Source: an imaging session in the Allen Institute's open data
# The picture stays, the eye moves, and different cells answer: upper-layer neurons of mouse visual cortex

Two neighbouring populations of neurons can prefer the same photograph and still take turns answering it. In this recording from primary visual cortex, a sideways flick of the mouse's eye switched one set of cells off and another on while the screen showed exactly what it had shown before. Part of what looked like unreliable firing depended on where the eye was pointing.

The eye movements had a second effect. The first flash after one recruited at least as many cells as a real change of picture, the event the mouse was paid to report, and may sometimes have fooled it. Then, halfway through the task, the mouse stopped working, and the cortex went on signalling changes.

## The circuit and the experiment

Excitatory neurons in layer 2/3 of primary visual cortex (V1) combine input from layer 4, from one another and from other brain areas, and pass the result to higher visual areas. Each views a small part of the retina, its receptive field. Here 482 of them were imaged 175 µm below the surface, in a patch about 350 by 400 µm, in one four-month-old female mouse. They carried GCaMP6s, a slow, sensitive calcium indicator that brightens when a cell fires.

The mouse was head-fixed and free to run. For an hour, a photograph flashed for 250 ms every 750 ms, with grey in between. Every so often it was replaced by another from a set of eight, and a prompt lick earned water. Licking early postponed the change, which never came within 3 s of a lick. A few flashes were omitted. The mouse had been trained on different photographs, and this was its third session with these. Grey-screen periods and a short film completed the recording.

The eye made 403 detected saccades, or rapid jumps, during the task. They were almost entirely horizontal, with a median size of about 7°, and 90% of flashes arrived within a 13° range of eye positions. These angles are estimated from the size of the eye in the video, so their absolute scale is rough.

Below, a cell counts as active on a flash if its fluorescence rose by more than four times its noise, after removal of the glow from surrounding axons and dendrites (the neuropil). Weak firing escapes this test. All measurements come from this one session unless other work is cited.

## A few cells answer each picture, in a consistent order

A repeated image activated 2.0% of the cells, about ten at a time, against 1.3% when the flash was omitted. Although 381 cells distinguished the images better than chance, only 85 answered their best image on at least 15% of its flashes. These regular responders supplied 60% of the summed response, and 77 of them reached that level for just one image. The population's activity identified the picture on 98% of held-out flashes. Such sparseness is familiar: Yoshida and Ohki (2020) found 1.5% of V1 neurons responding to a given natural image in awake mice, and 2.5% under anaesthesia.

Some quiet cells were simply waiting for a different stimulus. During the film, 73 cells responded at the same moment in at least half of the ten showings, where chance would give about three. Of these, 57 were not regular responders in the task. Omissions evoked little of their own. Twenty cells were more active then than during flashes, but they were nearly as active on a prolonged grey screen (12% of time windows, against 14% of omissions). Images probably just suppress them.

The regular responders kept a consistent order in time. Their calcium signals reached half height a median of 158 ms after image onset, with the central 80% spread from about 100 to 250 ms. The order was reproduced in separate trials (rank correlation 0.94) and held between the working and the resting mouse (0.82). Seven cells reached half height only after 300 ms and probably answer the picture's disappearance. Neighbours were scarcely more alike in timing than distant cells. The order therefore looks like a property of each cell's inputs and calcium handling, with no sign of a wave crossing the patch.

## A few degrees of eye position switch cells on and off

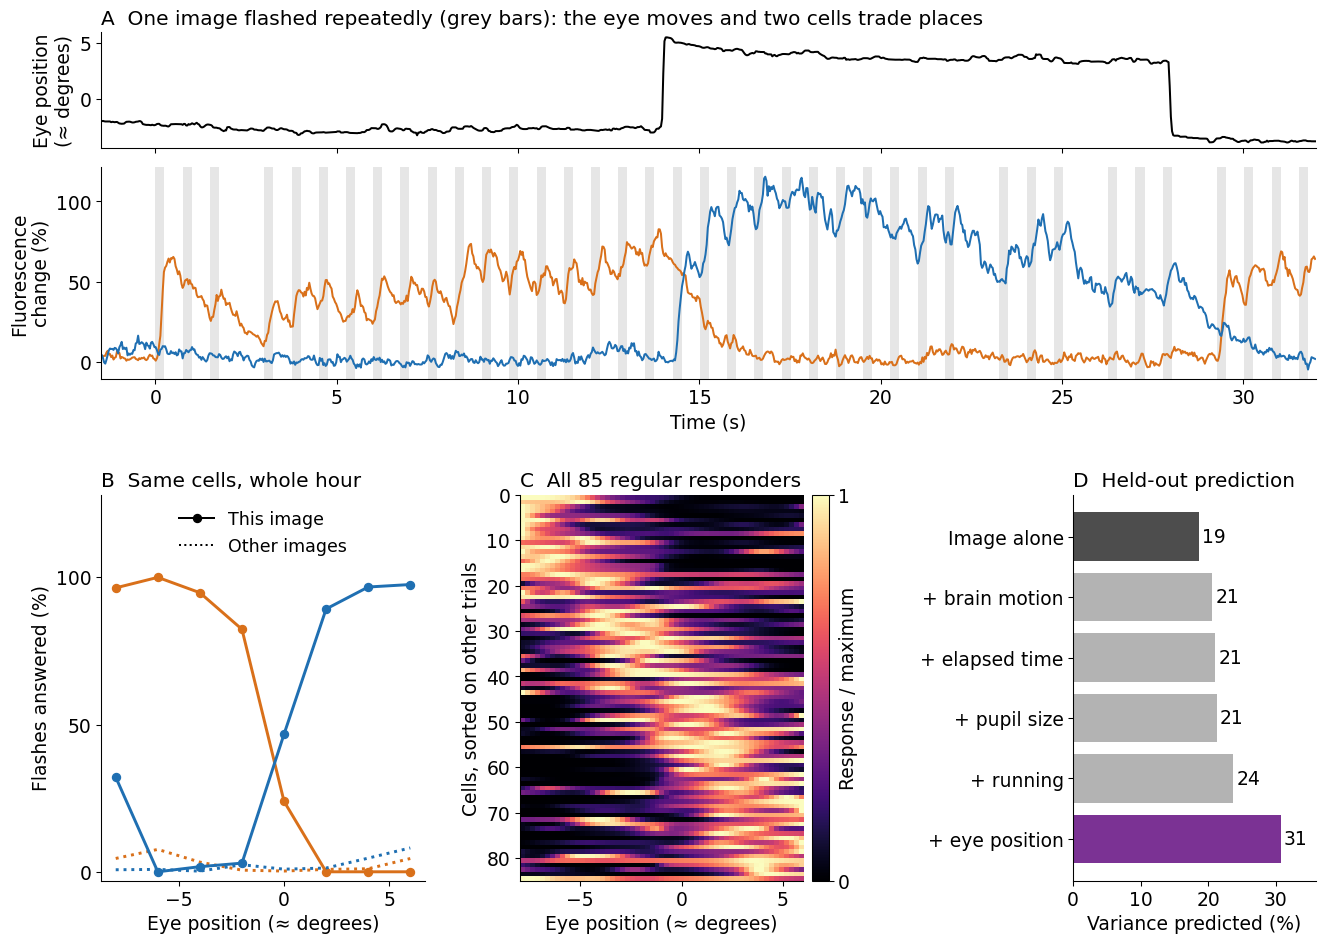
Panel A shows a particularly clear case. One photograph repeats for half a minute. One cell (orange) answers flash after flash until the eye jumps, then falls silent as another (blue) takes over. Fourteen seconds later the eye jumps back and they swap again. Over the whole hour, each answered more than 90% of these flashes on its favoured side and almost none a few degrees past the crossover, although the blue cell partly revived at the far extreme (panel B).

Such dependence was the rule. Eye position shaped the responses of 72 of the 85 regular responders, and 256 of all 482 cells, beyond what a time-shifted eye record produced. About 60 and 180 remained after allowing for behavioural state and recent saccades. The median regular responder answered its preferred image on 57% of flashes at its best eye position and 5% at its worst, with those positions chosen on separate trials. In 65 of the 85, the response at the worst position was less than a quarter of that at the best. Only nine kept more than half. Best positions covered the whole range that the eye visited (panel C). For the 34 cells whose response fell away on both sides within that range, the window was about 5° wide at half height, narrower than a typical saccade.

Eye position mattered more than the usual measures of behavioural state (panel D). Image identity alone predicted 19% of the regular responders' flash-to-flash variance. Adding eye position raised this to 31%, still leaving most unexplained. Adding running instead gave 24%, and pupil size, elapsed time or brain motion each gave 21%. The advantage remained when the mouse was working and running (26% rising to 36%) and when it sat still (13% to 20%). The tissue itself typically shifted by only about 1 µm across a saccade.

The probable mechanism is ordinary optics. A saccade slides the photograph across the retina, carrying an edge or patch of texture into one cell's receptive field and out of another's. A high firing threshold could then turn a modest change of input into a nearly all-or-none change of output. In keeping with this, the favoured eye position did little by itself: there, the median cell answered only 2% of flashes of other images. Among 24 cells with reproducible position curves for two images, the curves for the same image agreed well across trials (correlation above 0.8), while those for different images agreed much less (0.40).

That remaining agreement leaves room for some signal of eye position as such. One prediction of the optical account also went unconfirmed: the coarse pattern of neuropil activity did not slide across the patch in a consistent direction as the eye moved. Receptive fields were not mapped, so the mechanism remains an inference.

## Cells act together when they share a view

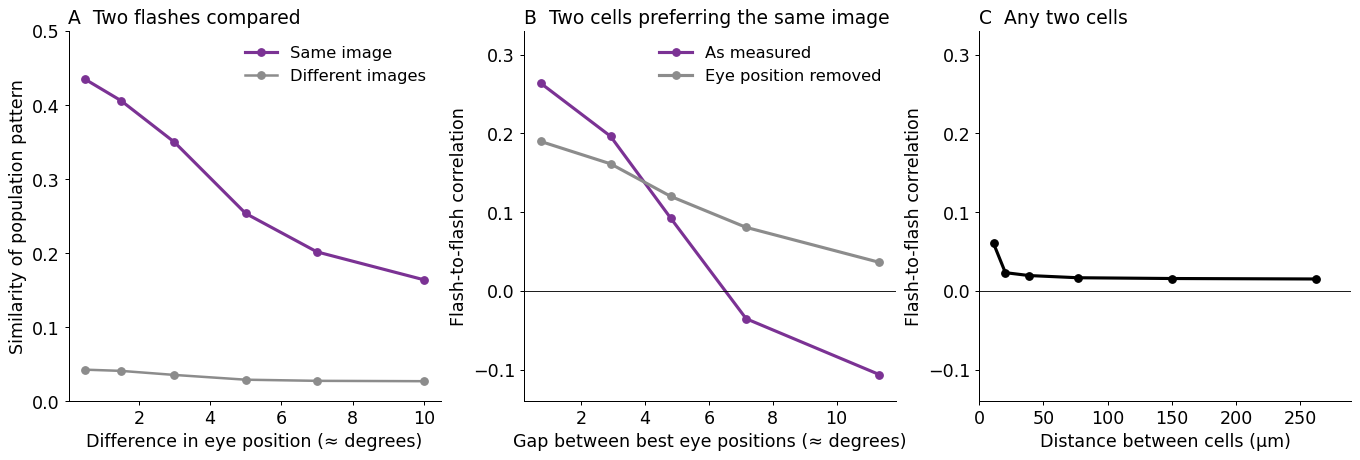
Each photograph thus had a family of population patterns. Two flashes of the same image, seen from within 1° of the same eye position, gave patterns with a similarity of 0.44, on a scale where 1 means identical. At 6–8° apart, the size of one saccade, similarity fell to 0.20. Different images gave 0.03 (panel A). Time did much less. With eye position matched, similarity was 0.47 for flashes under five minutes apart and 0.40 for flashes over half an hour apart. One saccade altered the pattern about three times as much as the passage of half an hour or more.

The picture's identity partly survived. A readout trained with the eye well to one side named the image on 97–98% of new flashes from that side, and on 65–84% from the other, where guessing gives about 13%. A downstream area would have something stable to work with, but would gain from pooling cells with different views.

Eye position also sorted cells into apparent teams and rivals (panel B). Among 488 pairs that preferred the same image, those with best eye positions within 2° of each other fluctuated together across its flashes, with a correlation of 0.26. Pairs whose best positions lay more than 9° apart were anticorrelated, at −0.11. That could be mistaken for mutual inhibition, but it vanished once eye position was accounted for, becoming +0.04. The teamwork largely remained, at 0.19. Cells with the same view probably share input or excite one another, although imperfect eye tracking could leave a similar residue.

These partners were scattered through the patch. Regular responders 25–100 µm apart shared a preferred image 14% of the time, the same as chance. Across all cells and images, correlations barely changed with distance, from 0.020 at 25–50 µm to 0.015 beyond 200 µm (panel C). Only immediately adjacent cells stood out, at 0.06, and light spilling between them could explain that.

## After a saccade, an old picture recruits as many cells as a new one

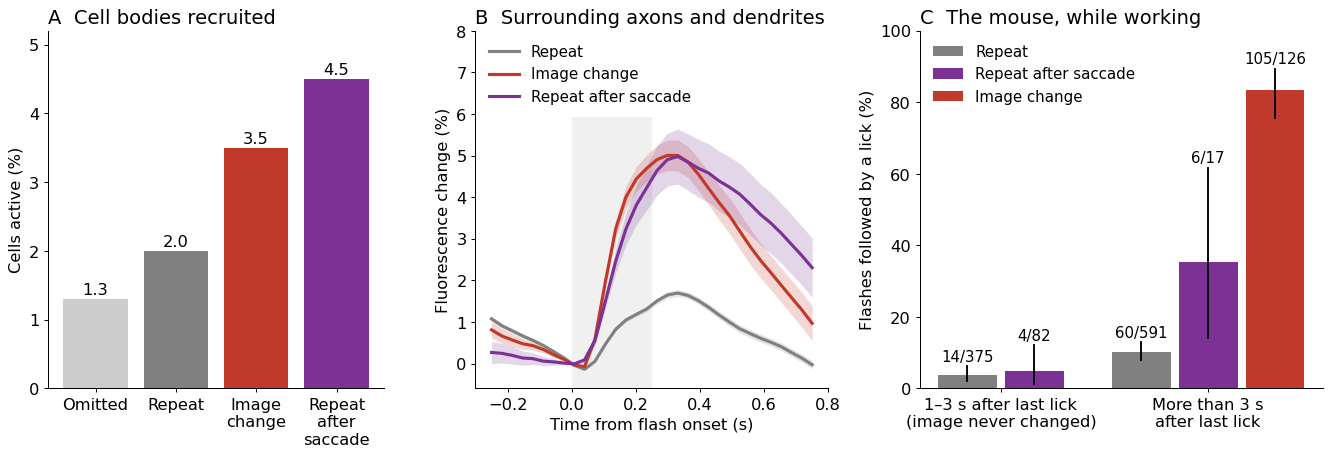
A change of image recruited 3.5% of cells, compared with 2.0% for a repeat. The usual explanation is adaptation: synapses carrying the repeated image weaken, and a new image arrives through fresh ones. A network with such synapses reproduces much of the neural activity and behaviour in this task (Hu and colleagues, 2021). It suggests a simple strategy for the animal, which is to lick whenever cortical activity jumps.

Saccades produced such jumps too. When the eye moved during the grey gap, the next flash of the unchanged image recruited 4.5% of cells (117 flashes; 95% confidence interval 4.0–4.9%; panel A). The neuropil brightened by about 5%, as it did for a real change, against less than 2% for an ordinary repeat (panel B). The surge did not need locomotion, since it was just as large after 37 saccades with the wheel essentially still. Nor was it simply that the new eye position offered a better view. Where the eye then stayed put, recruitment fell from 3.9% on the first flash to 2.6% and 2.4% on the next two.

Two mechanisms probably contribute. The shifted image reaches unadapted inputs, as a new image would. In addition, V1 is known to receive a non-visual saccade signal from the pulvinar nucleus of the thalamus (Miura and Scanziani, 2022). Saccades on the plain grey screen also raised activity here, from 1.4% to 2.5% of cells. And cells that responded at both the old and new eye positions exceeded their usual response by about 40%, no less than the roughly 35% in cells newly brought into play. A brief general increase in responsiveness, from a saccade signal or the arousal that accompanies it, would fit both observations, although those cells may also have received fresh inputs.

Whether the surge fooled the mouse is harder to tell (panel C). While it worked, most post-saccade flashes came within 3 s of a lick, when the image never changed and the mouse seldom started licking again. At longer delays, it licked after 83% of real changes, 10% of ordinary repeats and 6 of 17 repeats that followed a saccade (35%; 95% confidence interval 14–62%). On this small sample, saccades may have provoked some false alarms, while remaining less convincing than a change.

The number of cells recruited does not explain that difference: the post-saccade flashes in panel C recruited 4.1%, about the same as the working mouse's real changes (3.9%). But on these flashes the population signal 130–230 ms after onset was only about half as large. The mouse might rely on that early burst, discount activity that follows its own eye movements, or read which cells fire. The recording cannot choose among these.

## The change response follows running and arousal, even after the mouse quits

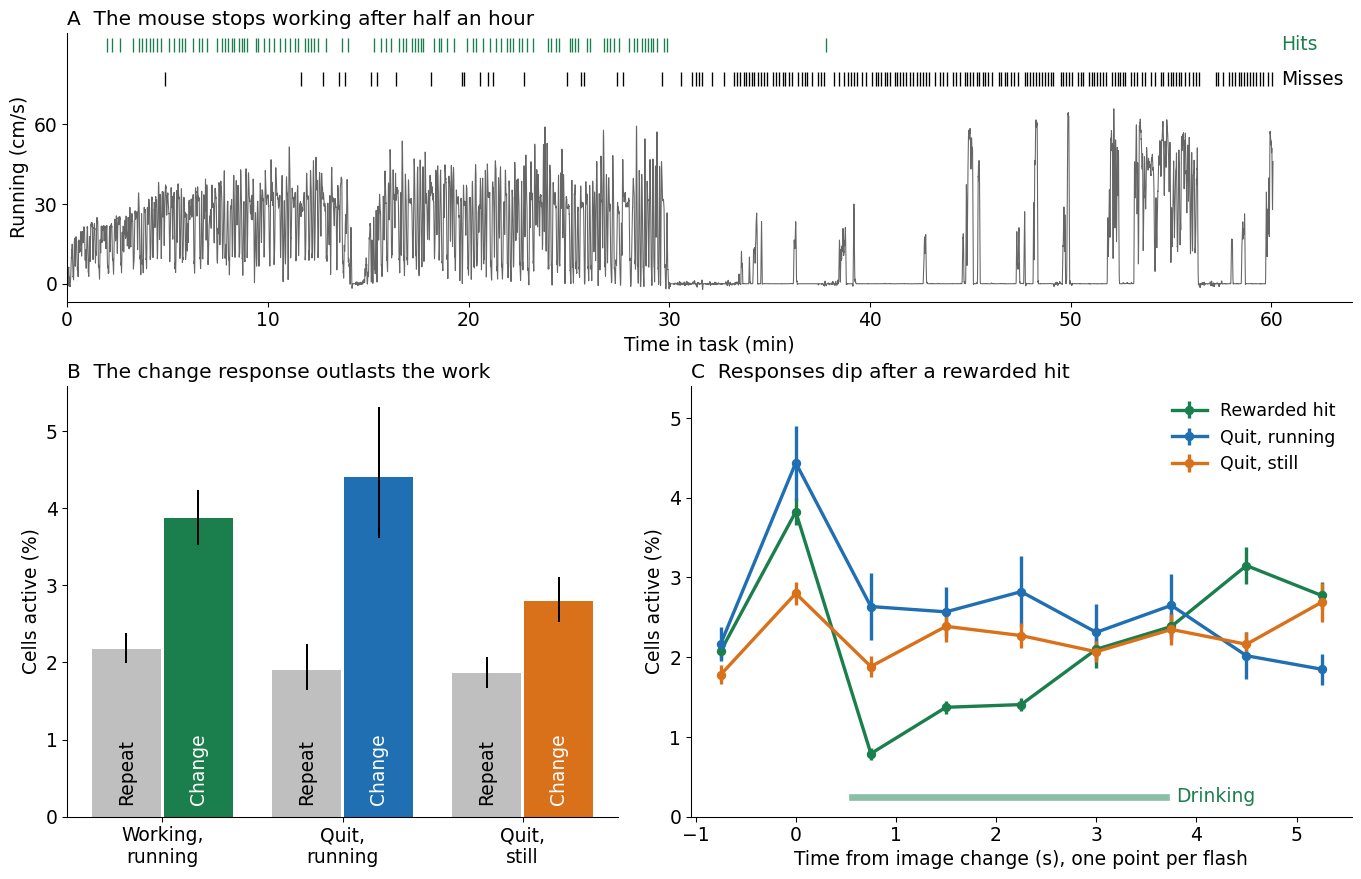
For thirty minutes the mouse ran almost continuously and caught 105 of 126 changes. Then, having drunk 0.76 ml, it stopped abruptly and caught just 1 of the next 156 (panel A). It was probably sated. It mostly sat still after that, but sometimes ran without working, which allows movement and task engagement to be partly separated.

While the mouse worked, changes recruited 3.9% of cells and repeats 2.2%. While it sat still, changes recruited only 2.8% and repeats 1.9%. Alone, that comparison would suggest that attention to the task amplifies changes. But when the mouse ran without working, changes recruited 4.4% and repeats 1.9% (panel B). The full response was back, with no report from the animal. This rests on only 24 changes, but the difference from sitting still was clear and persisted at matched eye positions. Image identity also carried over: at central eye positions, a readout trained on the working half was 96% correct after the mouse quit.

Running is known to increase visual responses in V1 (Pakan and colleagues, 2016). Here it strengthened responses to repeats as well as changes. Relative to rest, regular responders answered their preferred image about 1.7 times as strongly during work, whether it was new or repeated. During the late runs, the factors were 2.1 for changes and 1.8 for repeats. Counts of active cells hide the effect on repeats, partly because they include spontaneous firing, which was commoner at rest than during work. Arousal probably raises the circuit's gain for new and adapted input alike. Running cannot be separated from its companions, however. The pupil was about 40% wider during the late runs than during rest, and the eyelids were more open.

Within the working period, cortical activity bore some relation to success. The population signal 130–230 ms after a change, well before the typical lick at 560 ms, was nearly twice as large on hits as on the 21 misses. The number of cells eventually recruited differed little (3.8% against 3.4%). A strong early response may help a motivated mouse, but it was not sufficient to make this one lick once it had quit.

## The circuit goes quiet just after a rewarded hit

Adaptation alone predicts a response that falls after a change and then stays low. After hits, the cells instead dipped and recovered (panel C of the last figure). Recruitment fell from 3.8% at the change to 0.8% on the next flash, as low as if that flash had been omitted (0.9% during work). It stayed at 1.4% for two more flashes and was back to normal at 3 s, shortly before drinking ended. Over those three flashes, responses were 57% of what the image and eye position predicted. The loss was widespread, affecting 93 of the 107 cells with enough expected activity to judge.

Changes that the resting or idly running mouse ignored produced no such dip, and misses during work produced at most a shallow one. Licking outside reward periods left recruitment at 2.1%, and slow movement left it at 2.4%, so neither alone accounts for it. The eye stayed open. The brain did shift by about 5 µm as the mouse braked, which could exaggerate the first low point, but the dip outlasted that shift.

A plausible cause is a brief withdrawal of arousal-related drive, or a rise in local inhibition, as the animal turns from watching to drinking. The pupil narrowed over the same seconds. Five free rewards at the start were followed by little suppression, but are too few to rule out water itself as the trigger. Inhibitory cells were not recorded, so the cause remains a guess.

## What this patch of cortex passes on

In this mouse, layer 2/3 reported a particular picture seen from a particular eye position, through small, scattered groups of cells. Image and eye position largely set which cells could fire. Recent stimulation, saccades, running and the aftermath of a hit shaped how many did, and how strongly. Whether these sizes hold in other animals, or with more familiar pictures, cannot be told from one session. But a similar number of cells answered when the world changed, when only the eye moved, and when the running mouse no longer cared to respond. That number alone did not determine whether it licked.

